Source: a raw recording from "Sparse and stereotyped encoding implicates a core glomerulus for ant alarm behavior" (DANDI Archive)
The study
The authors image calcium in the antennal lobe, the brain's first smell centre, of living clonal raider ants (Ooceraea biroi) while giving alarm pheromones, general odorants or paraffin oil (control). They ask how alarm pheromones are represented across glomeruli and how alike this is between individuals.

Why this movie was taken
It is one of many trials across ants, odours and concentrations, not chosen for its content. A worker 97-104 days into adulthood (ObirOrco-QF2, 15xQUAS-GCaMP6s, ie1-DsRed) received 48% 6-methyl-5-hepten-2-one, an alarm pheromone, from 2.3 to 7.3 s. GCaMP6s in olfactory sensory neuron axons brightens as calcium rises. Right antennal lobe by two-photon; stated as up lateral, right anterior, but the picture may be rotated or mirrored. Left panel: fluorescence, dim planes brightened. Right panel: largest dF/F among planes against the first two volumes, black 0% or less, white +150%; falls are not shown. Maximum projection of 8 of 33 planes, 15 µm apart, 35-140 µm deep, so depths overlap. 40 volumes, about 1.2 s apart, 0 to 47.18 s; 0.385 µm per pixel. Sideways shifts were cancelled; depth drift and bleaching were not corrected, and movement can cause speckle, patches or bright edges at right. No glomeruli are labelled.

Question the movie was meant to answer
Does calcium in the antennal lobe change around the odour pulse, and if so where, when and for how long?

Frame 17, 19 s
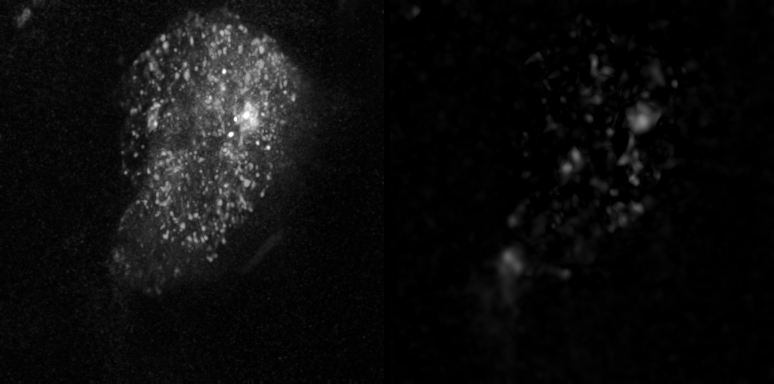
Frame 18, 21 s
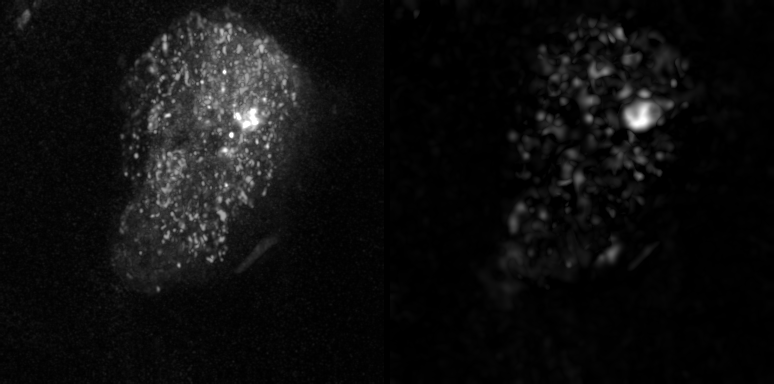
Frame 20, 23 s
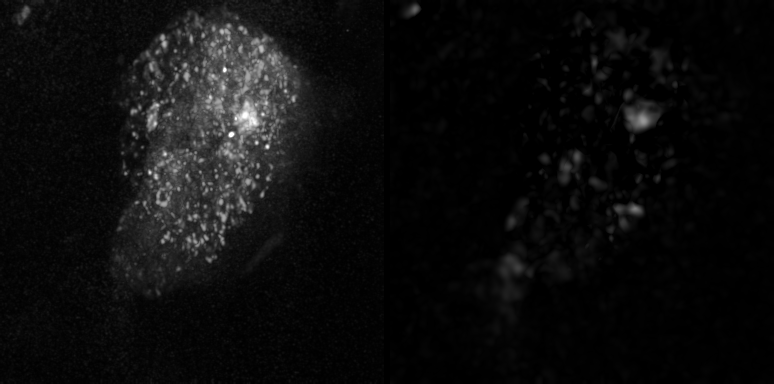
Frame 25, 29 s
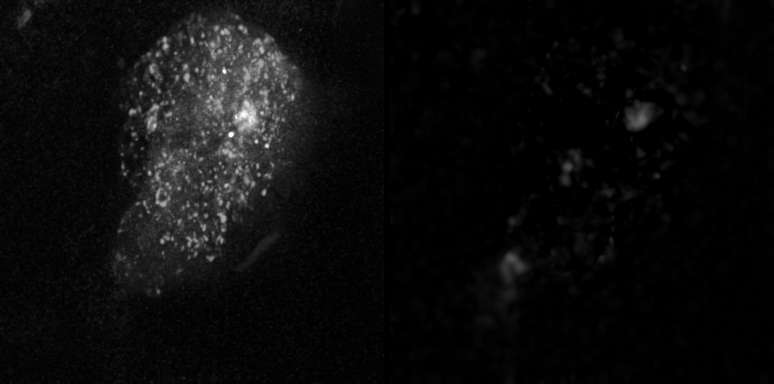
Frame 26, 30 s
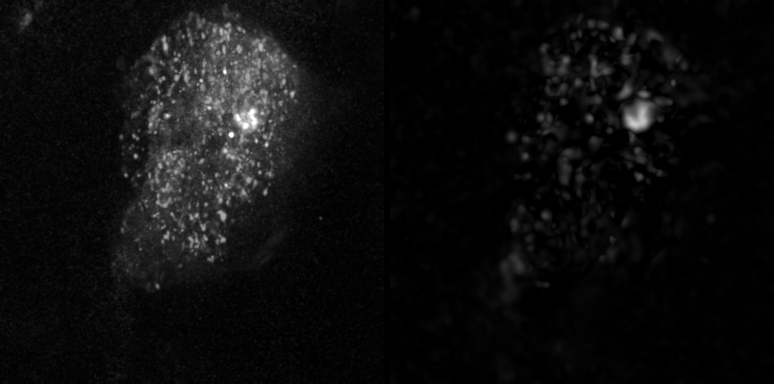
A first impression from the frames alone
A steady plateau outlasts the odour by more than 25 s while the lobe lies near its starting position. Seen: at 19, 23, 29 and 34 s speckle across the lobe is low and the surrounding terminals lie close to their resting arrangement, yet this region stays about 25-40% up and is often the clearest rise in the lobe. The position match makes displacement a weak explanation. Inference: the near-constant level suggests maintained input rather than passive calcium clearance, and possibly a lasting alarm signal in one sensory channel. This is separate from the apparent late growth, because it rests on quiet volumes only.

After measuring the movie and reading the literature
Scent-evoked glow outlasts the pheromone pulse
In one trial in one ant, a small spot in the brain's smell centre stayed about 40% brighter for at least 27 seconds after a 5-second puff of alarm scent, even when the brain lay close to where it started, but lingering scent could explain this as well as nerve cells that stay active.

Four tests this claim needs could not be run: a paraffin-oil trial, an odour trace at the antenna, full-stack depth registration, and a recording until the glow ends. The cause of the plateau is therefore untested; what follows concerns the brightness itself.

In one trial of one ant, a spot in the antennal lobe stays brighter after a 5 s puff of alarm pheromone, up to 26.6 s after it ended. This holds in 8 of 8 volumes where the lobe lies near its starting position, with an excess of 34-44% over frame 1. Texture there matches frame 1 about as well as the two baseline frames match each other. The spot exceeds all 246 control patches in 7 of 8 frames against frame 1 and in 8 of 8 against both baseline frames. A further test asked how much the spot varies with position alone: at most 20% among 164 matched late pairs. All 11 matched baseline-to-late pairs exceed that.

Several measurements go against a simple reading. There are only two baseline volumes, themselves 17-20% apart at the spot. Brightness tracks displacement (r = -0.75), and small moving ROIs do not separate the spot. The plateau falls slightly.

The movie is a maximum projection of 8 of 33 planes, with dF/F taken as the largest value among planes. That can turn depth movement into a rise, and surely contributes to the late peaks. It is an unlikely source of the whole plateau, since frames with matching texture keep it, but planes between those shown were not seen.

Repeats are mixed. Counting this movie, 3 of 4 trials at 48%, from 2 of 3 ants, hold a spot bright to the end; the fourth is weak and gone by 47 s. Late position matching failed in the same-ant repeat. At 3% the probable same spot gives only a passing rise, while another spot rises late. Propionic acid also gives a lasting, position-matched spot, so this is not peculiar to alarm pheromone.

The near-flat course argues against indicator decay alone (established knowledge), but maintained input may simply be maintained odour at a very high dose. A spot that faded by about 26 s in another ant shows only that not every channel stays on. A lasting neural alarm state is possible, about 10%, and unshown.

The source paper could not be opened. The nearest opened paper, PMC11265976, plots such time courses and sums responses to the last frame; PMC5960692 reports prolonged sensory-axon calcium in flies. What is left as new is a position-matched check in one trial: a real but largely expected finding.

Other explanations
Probabilities are for the main cause and, with the best explanation (0.48), add to 1.
1. Persistent receptor or cell signalling (0.12) or slow calcium clearance (0.20). For: spots differ in time course within one ant. Against: untested; a near-flat course argues against simple exponential decay, though indicator saturation could flatten it.
2. Spontaneous or non-odour brightening, including air-flow or handling effects (0.10). For: no vehicle trial; a late-rising spot about 20 s after the 3% pulse. Against: the same structure brightened in 2 of 2 48% trials of this ant.
3. Depth or position shift alone (0.08). For: r = -0.75 between brightness and resemblance to frame 1; planes shown are 15 um apart; only 8 of 33. Against: 11 of 11 matched pairs exceed the spot's own 20% maximum variation; frames matched in the displaced state also rise (frame 4 to 15: 1.42, controls at most 1.21). Some other displaced pairs, such as 7 to 11 (1.19, controls up to 1.33), do not exceed all controls.
4. Bleaching, saturation or display (0.02). Bleaching lowers signal; saturated pixels at the spot are 0-5% in frames 17, 20, 25, 29. Saturation reaches 45% in displaced frames, so late peaks are underestimated in the left panel.

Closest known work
NEAREST OPENED: PMC11265976. Same: species, indicator, imaging protocol, 48% dose, glomerular time series, response summed to frame 40. Differs: no statement on persistence found; motion-affected trials excluded, no position-matching described. Left as new: only the position-matched check that one spot stays up to 26.6 s after the pulse in one trial.
PMC5960692 (opened): fly receptor-axon calcium with 'prolonged' responses outlasting a 10 s odour; most glomeruli return to baseline within the 20 s recording; odour offset checked by photoionisation detector. Same: axon calcium can outlast odour. Differs: dilute general odours, fly, shorter.
PMC10334690 (source; could not be opened).
PMC9941220 (opened): alarm behaviour of this ant; no imaging.
PMC13733831 (opened, a check: nothing relevant found).
PMC4994068 (not opened, abstract): strong odour gives sustained peripheral responses in fly sensory neurons.
PMC6038709 (not opened, abstract): calcium extrusion after odour response in fly sensory neurons.

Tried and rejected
First script failed on an import. Moving-maximum ROI at sigma 3 did not separate the spot (up to 14 controls as high), so single-terminal measures are unreliable. Late position matching failed in the same-ant repeat (0 pairs at correlation 0.70); at a first, slightly different ROI there the spot was within the control range in the best-matched late frames (frame 16: 1.20, control maximum 1.57). The 3% trial gave 0 of 13 matched pairs above its own variation. The third 48% ant was weak. The automatic first peak in the propionic-acid movie was not the lasting spot; its second peak was. Using the bright displaced frames as evidence of calcium growth was rejected because they track position.

